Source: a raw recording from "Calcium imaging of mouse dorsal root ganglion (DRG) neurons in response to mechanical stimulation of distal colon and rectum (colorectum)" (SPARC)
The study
The authors image whole DRGs ex vivo, still connected to the colorectum, to characterise how colorectal sensory neurons respond to mechanical and chemical stimuli and where they lie in thoracolumbar and lumbosacral ganglia.

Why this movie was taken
It is one of many recordings across mice, ganglia and stimuli; nobody chose it for what it shows, and it may be uneventful. It films the S1 DRG of a female mouse, 17.5 weeks, zymosan group. VGLUT2 sensory neurons express GCaMP6f (brighter when calcium rises); widefield. Only a small share of a ganglion's neurons serve the colon. The stimulus, read from the file name, is mucosal shear (fluid flow along the colorectal lining); onset times are not recorded. Top: fluorescence as deposited, reduced in size. Bottom: same field, aligned, each spot's rise over baseline relative to its surroundings (black none, white 4%), lightly smoothed; it hides field-wide changes, and focus shifts, movement or debris can light it up. Rings or crescents there during tissue shifts are probably dust on the optics. 175 frames, about 35 s (timed from this mouse's other recordings), one in 12 kept, so brief events can be missed. Scale not recorded.

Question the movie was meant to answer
Do any S1 DRG neurons change their calcium signal during colorectal mucosal shear, and if so which ones and when?

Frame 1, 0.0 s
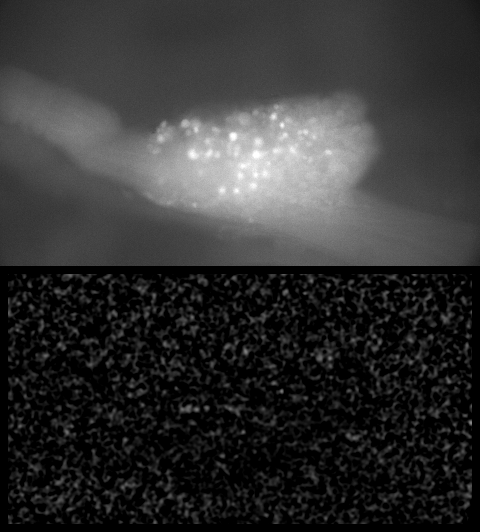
This S1 dorsal root ganglion holds the cell bodies of sensory neurons whose single axon splits, one branch running to peripheral targets and the other to the spinal cord. The tissue narrows into a nerve trunk at one end, and a paler, streaked fibre bundle leaves at the other; the frame does not show which is the dorsal root. In colorectal afferents, shear on the mucosa is thought to open mechanically gated channels in the endings. If spikes reach the ganglion and invade the soma, voltage-gated calcium channels open and GCaMP6f brightens, so this recording tests which cell bodies are reached. Zymosan, commonly used to inflame the colon, may have sensitised these endings, but one recording cannot show that. Few responders are expected: in earlier work with this preparation in mice, S1 held about 8% of 791 colorectal afferents from 14 animals, and about a fifth of those were the shear-sensitive mucosal class (PMC6513768).

At the start the ganglion looks quiet. Several dozen round somata stand out over a diffuse glow from deeper, out-of-focus cells and fibres, but steady brightness mixes GCaMP6f expression, resting calcium and depth, so the brightest neurons need not be active. The rise-over-baseline view is mostly noise; a short row of faint marks in the ganglion is far too weak to call firing and is probably dust on the optics. No colon-serving neuron can be identified yet.

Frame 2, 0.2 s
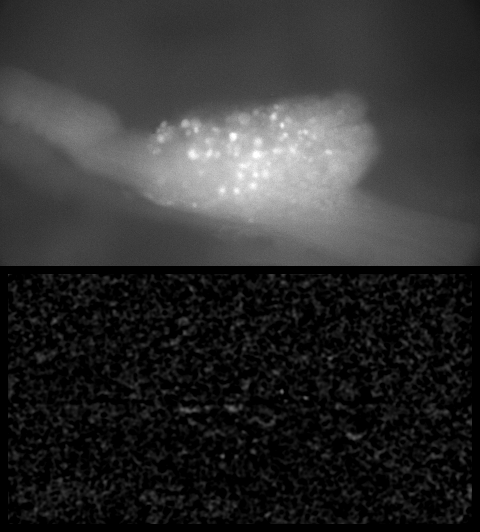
The S1 neurons remain quiet: no soma shows a clear calcium rise over this 0.2 s, and the same cells stand out at much the same brightness as before. GCaMP6f would usually begin to report a burst of spikes within this time, so no strong volley seems to have reached these in-focus cell bodies. Shear may not have begun, or the few colon afferents may be silent, too weakly active or out of focus.

The faint row in the ganglion persists as short arcs that are displaced from the bright somata rather than filling them. The same arcs sit in the same part of the field in this ganglion's other shear recording, so they are probably dust rings on the optics, not neurons. Tiny faint points also coincide with a few small, sharp somata in separate parts of the ganglion. Shared by several cells and barely above noise, they more likely reflect the tissue's position and focus than a common response, though weak activity cannot be excluded.

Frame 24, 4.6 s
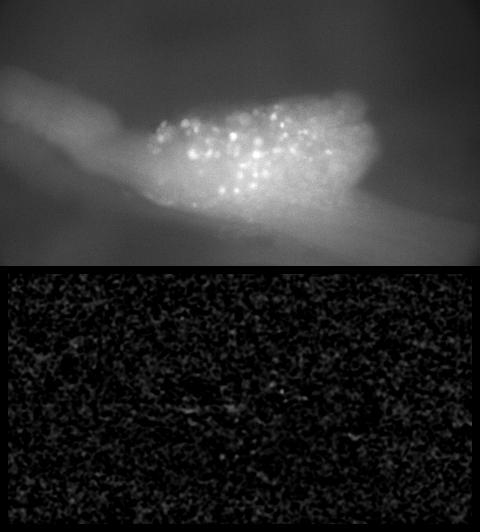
One S1 neuron has produced a brief calcium transient, the first convincing response here. A dim cell near the ganglion's long upper margin, tucked against a brighter soma, is at baseline until 2.6 s, jumps by about 12% at 2.8 s, halves in roughly 0.6 s and is down to about 1% by 4.6 s. A rise within one sampled step followed by slower decay in a cell-sized spot fits one or a few spikes invading the soma, opening voltage-gated calcium channels, followed by calcium clearance and GCaMP6f unbinding. In this preparation single action potentials usually raise GCaMP6f by more than 3%, and the signal recovers within 1 to 2 s (PMC6513768). Tissue movement is unlikely, because the neighbouring somata and faint arcs barely change as it flashes.

Whether shear drove it is unclear, but spontaneous firing is somewhat favoured. Distension shifts this same ganglion bodily at each pressure step in this mouse's other recordings, and the tissue holds still throughout this event. The other visible somata stay quiet, and the small faint points persist without a transient's time course, supporting a position or focus effect.

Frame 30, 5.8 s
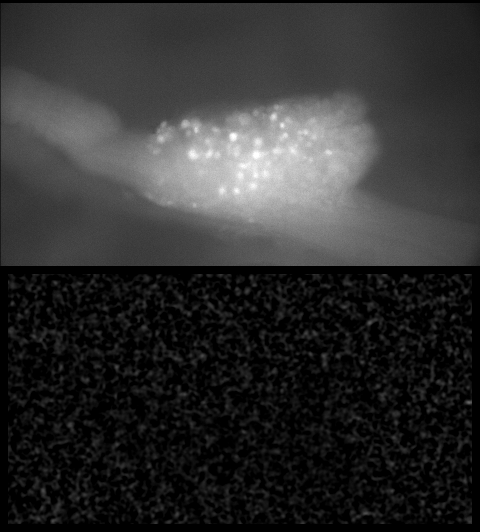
The ganglion has just been shifted, and this probably marks the start of shear. At 5.8 s blank strips appear along two edges of the deposited image, showing that the tissue had moved by about half the width of a small soma and was brought back into register. In this mouse's distension recordings the same ganglion shifts in four growing steps, like the pressure series, and its other shear recording shows a single shift at about the same delay. Load on the colorectum therefore probably tugs the ganglion through its nerve.

The S1 neurons themselves stay quiet: no soma shows a new transient, and the cell that peaked at 2.8 s does not fire detectably again. If the shift dates the shear onset, that cell fired about 3 s before it, so its discharge was more likely spontaneous than shear-evoked. The faint arcs and the points over small somata hold until about 5.4 s, weaken together by 5.6 s and are gone at 5.8 s. Separate neurons would rarely clear calcium in such step, so dust now falling elsewhere on the tissue, and slightly changed focus, explain the loss.

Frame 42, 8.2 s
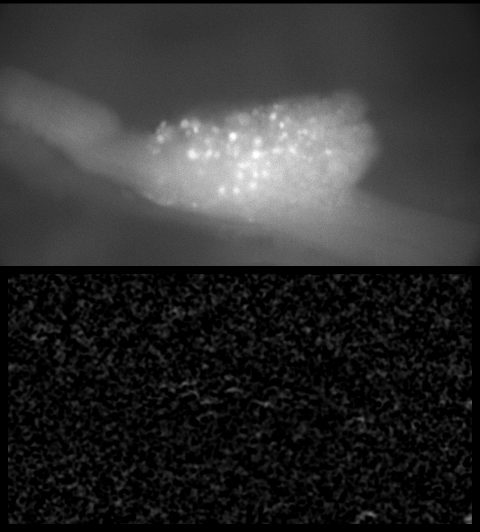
The S1 neurons stay quiet for another 2.4 s: no soma lights up and decays as the cell near the upper margin did at 2.8 s, and that cell does not visibly fire again. The ganglion remains in its shifted position, so shear is probably on, and it is driving no detectable firing in the in-focus neurons. The few colon afferents may lie deeper or fire too sparsely to raise somatic calcium enough for GCaMP6f to show it.

Faint arcs among the somata re-form at new places, flickering near noise and clearer by 8.2 s. They do not fill cell bodies, and they are what fixed dust would produce once the tissue has moved beneath it. A faint patch at the edge of the nerve trunk near 7.8 s is not a cell body and fades by 8.2 s, so it is probably displacement rather than axonal calcium.

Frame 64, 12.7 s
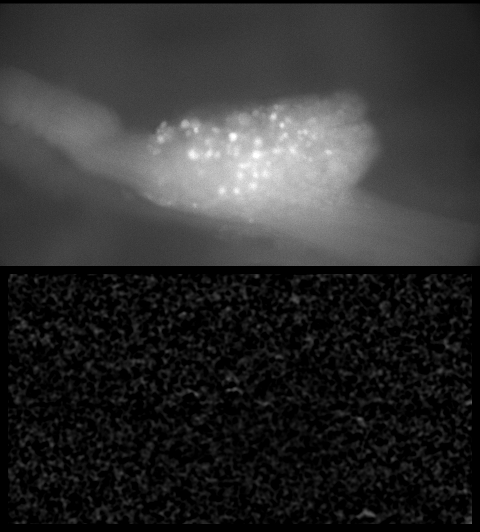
The S1 neurons stay quiet for a further 4.5 s: no cell body shows a rise and decay, and the one near the upper margin has not visibly fired again in the nearly 10 s since its peak. That transient stayed above baseline for well over a second, so a repeat of similar size would have been caught, although a much weaker response could be missed. The ganglion is still held in its shifted position, which suggests that shear continues. A slowly adapting afferent under effective shear would be expected to keep its soma calcium raised, and no in-focus neuron does so. In earlier recordings of pelvic-nerve colorectal afferents, threshold stimuli lasting seconds evoked only a few spikes (PMC6513768), so weakly driven cells would be hard to see.

The faint arcs flicker, appear as paired lines at 11.9 s and thin again by 12.7 s, still without filling a cell. Two curved patches, at the ganglion's blunt end and over the fibre bundle beyond, came up after the shift and persist without a transient's time course, so they are probably dust rather than axonal calcium.

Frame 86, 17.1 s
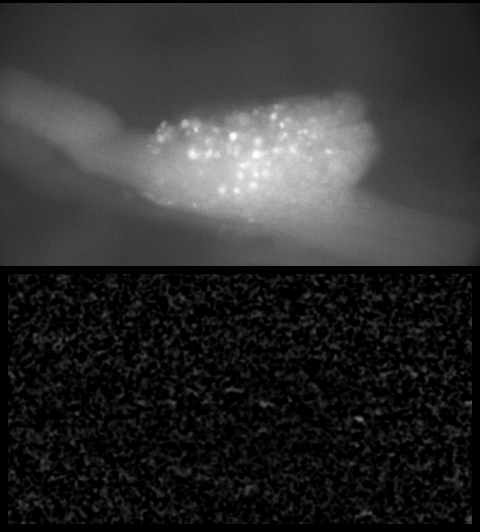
The S1 neurons stay quiet for another 4.4 s: no soma shows a clear rise and decay, and the cell near the upper margin has now gone over 14 s without a visible repeat. Halfway through the recording, one brief transient is still the only convincing response. The tissue is still shifted, so shear has probably been running for about 11 s without evoking bursts or sustained firing in any in-focus soma. Sparse spontaneous firing remains the simplest account of the lone transient.

A patch on the nerve trunk's edge peaks at 13.3 s, is nearly gone by 14.1 s and faintly returns at 16.3 s. Bundled axons can carry calcium signals, but this patch hugs the tissue edge and is not cell-shaped, so movement or drifting debris is more likely. The mark near the blunt end persists, shows as a complete ring at 15.5 s and a more compact spot at 17.1 s. A ring of that kind is dust, not a weakly active cell. A faint straight line crosses tissue and bath alike, so it is probably a camera artefact.

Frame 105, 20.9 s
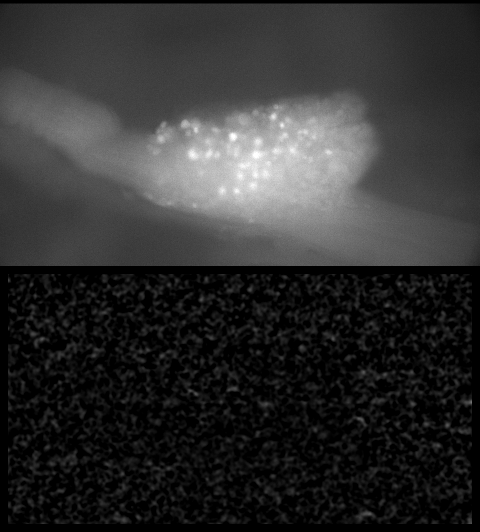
The S1 neurons stay quiet for another 3.8 s: no soma shows a convincing calcium rise and decay, and the ganglion keeps its shifted position. Continued mucosal shear, if that is what holds it there, is therefore not driving sustained firing in the in-focus cells. A faint point appears near the ganglion's long upper margin at about 20.1 s and fades within roughly half a second. Its time course resembles a small transient, but it rises only 2 to 3% over a dim background and lies at or just beyond the tissue edge rather than in a visible soma. It is therefore more likely noise, edge movement or drifting debris than a second response, though a small, brief one cannot be strictly excluded.

The mark near the blunt end alternates between a compact patch and an open crescent. A calcium rise should fill the soma, so dust seen against slightly moving tissue is the better reading. The patch over the fibre bundle is similarly curved and persistent, which argues against axonal calcium there.

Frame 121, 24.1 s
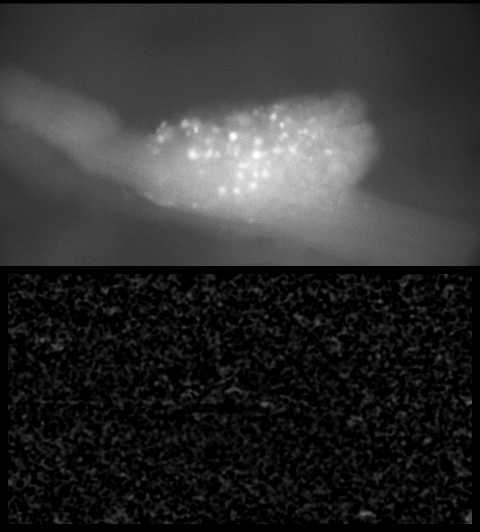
The S1 neurons stay quiet for another 3.2 s: no soma shows a clear calcium rise and decay, and the cell near the upper margin has gone more than 21 s without a visible repeat. The ganglion is still held in its shifted position, so shear has probably been running for about 18 s with no detectable response in focus. That makes the single early flash look still more like a rare spontaneous discharge.

A faint point beside one of the bright somata in the middle of the ganglion is still there at 24.1 s. It is not a new onset: it has been present at a similar level since the tissue shifted, lies at the cell's edge and runs into the straight camera line. Low-rate firing is therefore unlikely, and dust and camera structure explain it. The other arcs also waver, and the mark near the blunt end shifts from a crescent to a diffuse smudge, which again suggests small movements rather than neuronal activity.

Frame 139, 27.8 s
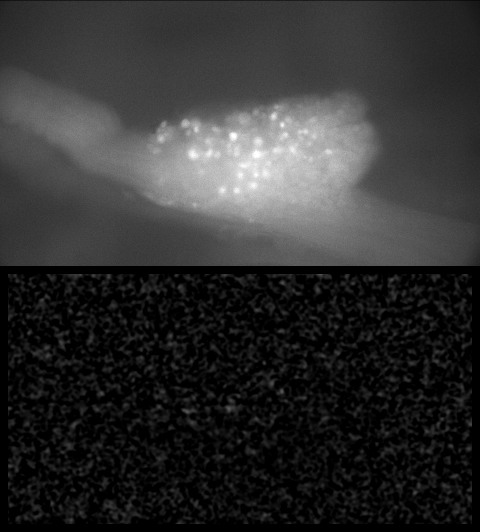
The ganglion has returned to its original position, which probably marks the end of shear. The blank strip along the image edge, present since 5.8 s, is lost between 27.6 and 27.8 s, a shift lasting about 22 s; the other shear recording of this ganglion shows one of the same length. No in-focus soma rises and decays as the tissue is released, and the cell near the upper margin has gone 25 s without a visible repeat. Neither steady flow nor its apparent end drives detectable firing here, though deeper or weakly firing afferents could be missed.

The faint point beside a bright mid-ganglion soma, the mark near the blunt end and the patch over the fibre bundle all disappear at this same step. Separate neurons and a fibre bundle would be unlikely to lose calcium together this abruptly, so dust lit up by the tissue's displacement explains all three. The new faint marks at 27.8 s lie away from the bodies of the bright somata, where dust arcs would reappear as the tissue moves back.

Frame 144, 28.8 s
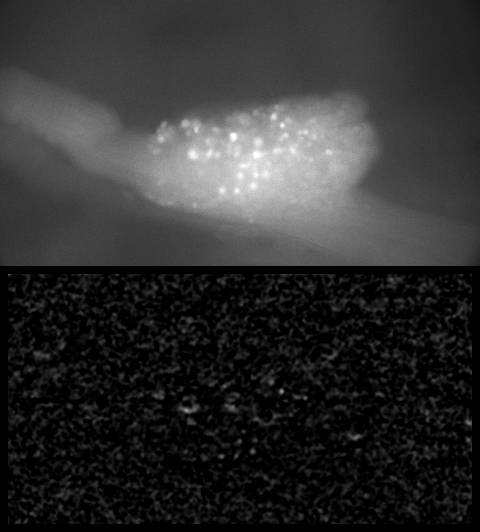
The S1 neurons still show no convincing calcium transient, and the cell that peaked at 2.8 s has gone 26 s without a visible repeat. Faint marks return together at 28.0 s, as arcs among the bright somata and a crescent near the blunt end, then persist. Unrelated neurons would not be expected to switch on in one step, so this fits tissue that has settled back with the same dust over it.

One point does fill a small, sharp soma toward the upper margin, and fainter points appear over other small somata lower in the ganglion by 28.4 s. These are the same cells that carried faint points before the tissue shifted at 5.8 s, and their contrast against their surroundings has simply returned to its earlier level. They probably dimmed while displaced, through a slight focus or resampling change, and recovered together. No firing need be invoked, and nothing here suggests a discharge after shear.

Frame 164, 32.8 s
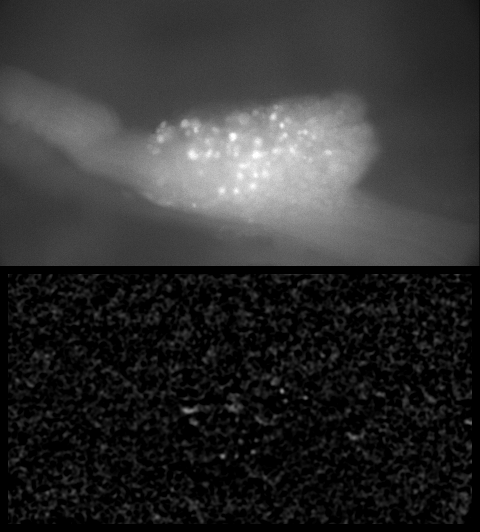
The S1 neurons stay quiet for another 4 s: no soma shows a distinct calcium rise and decay, and the cell that peaked at 2.8 s has gone 30 s without a visible repeat. The tissue stays in its original position, so this is probably a period after shear, and no in-focus neuron shows an after-discharge.

The small, sharp soma toward the upper margin keeps its faint point throughout, with only slight flicker, whereas the transient at 2.8 s had almost faded in under 2 s. Its contrast matches that of the opening seconds, as does that of the other compact somata, so the points reflect the tissue's resting position and focus rather than steady low-rate firing. The crescent near the blunt end and the arcs among the somata also persist, as dust would. A thin streak along the upper tissue edge at 30.8 s does not fill a cell body, so it is probably slight movement.

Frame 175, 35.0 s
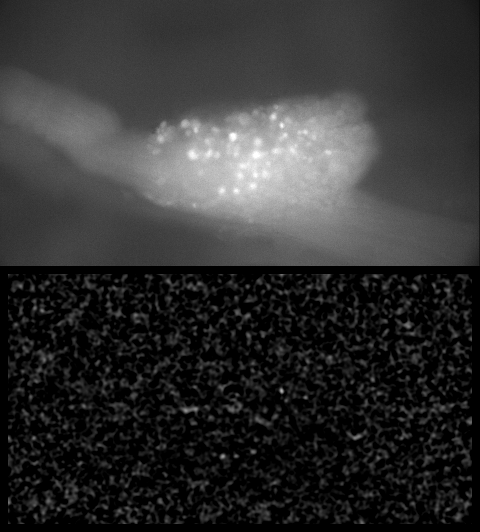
The S1 neurons end the recording quiet: no soma shows a new calcium rise and decay over these last 2.2 s, and the cell that peaked at 2.8 s never visibly fires again. The small, sharp soma toward the upper margin and those lower in the ganglion keep their faint points together, at the contrast they had in the opening seconds, which favours position and focus over firing. A diffuse patch at the nerve trunk's edge from 33.6 s has no transient's time course, so slight movement is likelier than axonal calcium. The grainier final frame is noise across tissue and bath alike.

Over 35 s, then, one neuron gave one convincing brief transient, and it came about 3 s before the ganglion's 22 s shift, the probable period of shear. During that shift no in-focus cell responded. The lone discharge is therefore more likely spontaneous than shear-evoked, although the link between shift and shear is inferred. Colon afferents that are deep, weakly firing or active between sampled frames could have been missed, so this does not show that S1 lacks shear-sensitive neurons.

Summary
S1 sensory neurons link the periphery to the spinal cord. Shear is thought to open mechanically gated channels in colorectal endings. If the resulting spikes invade the soma, voltage-gated calcium channels open and GCaMP6f brightens.

Over 35 s the ganglion was almost entirely quiet. One dim cell beside a brighter soma near the long upper margin was at baseline at 2.6 s, rose about 12% at 2.8 s, halved in roughly 0.6 s and was nearly back by 4.6 s. This fits one or a few spikes followed by calcium clearance and GCaMP6f unbinding. It did not visibly fire again, and no other in-focus soma showed a convincing rise and decay.

From 5.8 s to about 27.6 s the whole ganglion sat shifted by about half the width of a small soma. Its other shear recording shows one shift of the same length, and its two distension recordings show four growing shifts, like the pressure series. The shift therefore probably marks shear pulling on the ganglion through its nerve. The arcs in the rise-over-baseline view moved with it and are probably dust.

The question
The movie answers this partly. One S1 neuron changed its calcium signal, at 2.8 s, but about 3 s before the probable shear onset. No in-focus neuron showed a transient during the shift or after it.

The lone discharge is thus more likely spontaneous than shear-evoked. This rests on reading the shift as the stimulus; the onset itself is unrecorded, and nothing identifies the cell as a colon afferent. Deep, weakly active or briefly active neurons could have been missed. A quiet S1 ganglion is not surprising: earlier work found S1 to hold about 8% of 791 colorectal afferents from 14 mice, a fifth of them shear-sensitive mucosal afferents, or roughly one recorded per animal (PMC6513768).

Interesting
1. The responding neuron recovered in under 2 s. In this preparation a single action potential usually raises GCaMP6f by more than 3%, with recovery in 1 to 2 s (PMC6513768), so one or a few spikes suffice. I am confident of the transient and moderately confident that it was spontaneous. Timed, repeated shear with nerve recording would settle this.

2. The brightest somata at rest gave no convincing transient, while the responder was a dim cell. Steady brightness may reflect GCaMP6f expression, depth or raised resting calcium rather than excitability. Confidence is moderate that the bright cells stayed quiet, low on why. Electrical stimulation of the nerve would show whether they can respond, and ratiometric calcium imaging would compare resting levels.

3. Several small, compact somata lost contrast when the ganglion shifted and regained their opening level when it returned. This looks like lasting activity after 28 s but more likely reflects position and focus; confidence in a neuronal cause is low. A calcium-insensitive fluorophore imaged alongside GCaMP6f would test it, and logging flow with the shift would show whether the tissue's own movement can time the stimulus.

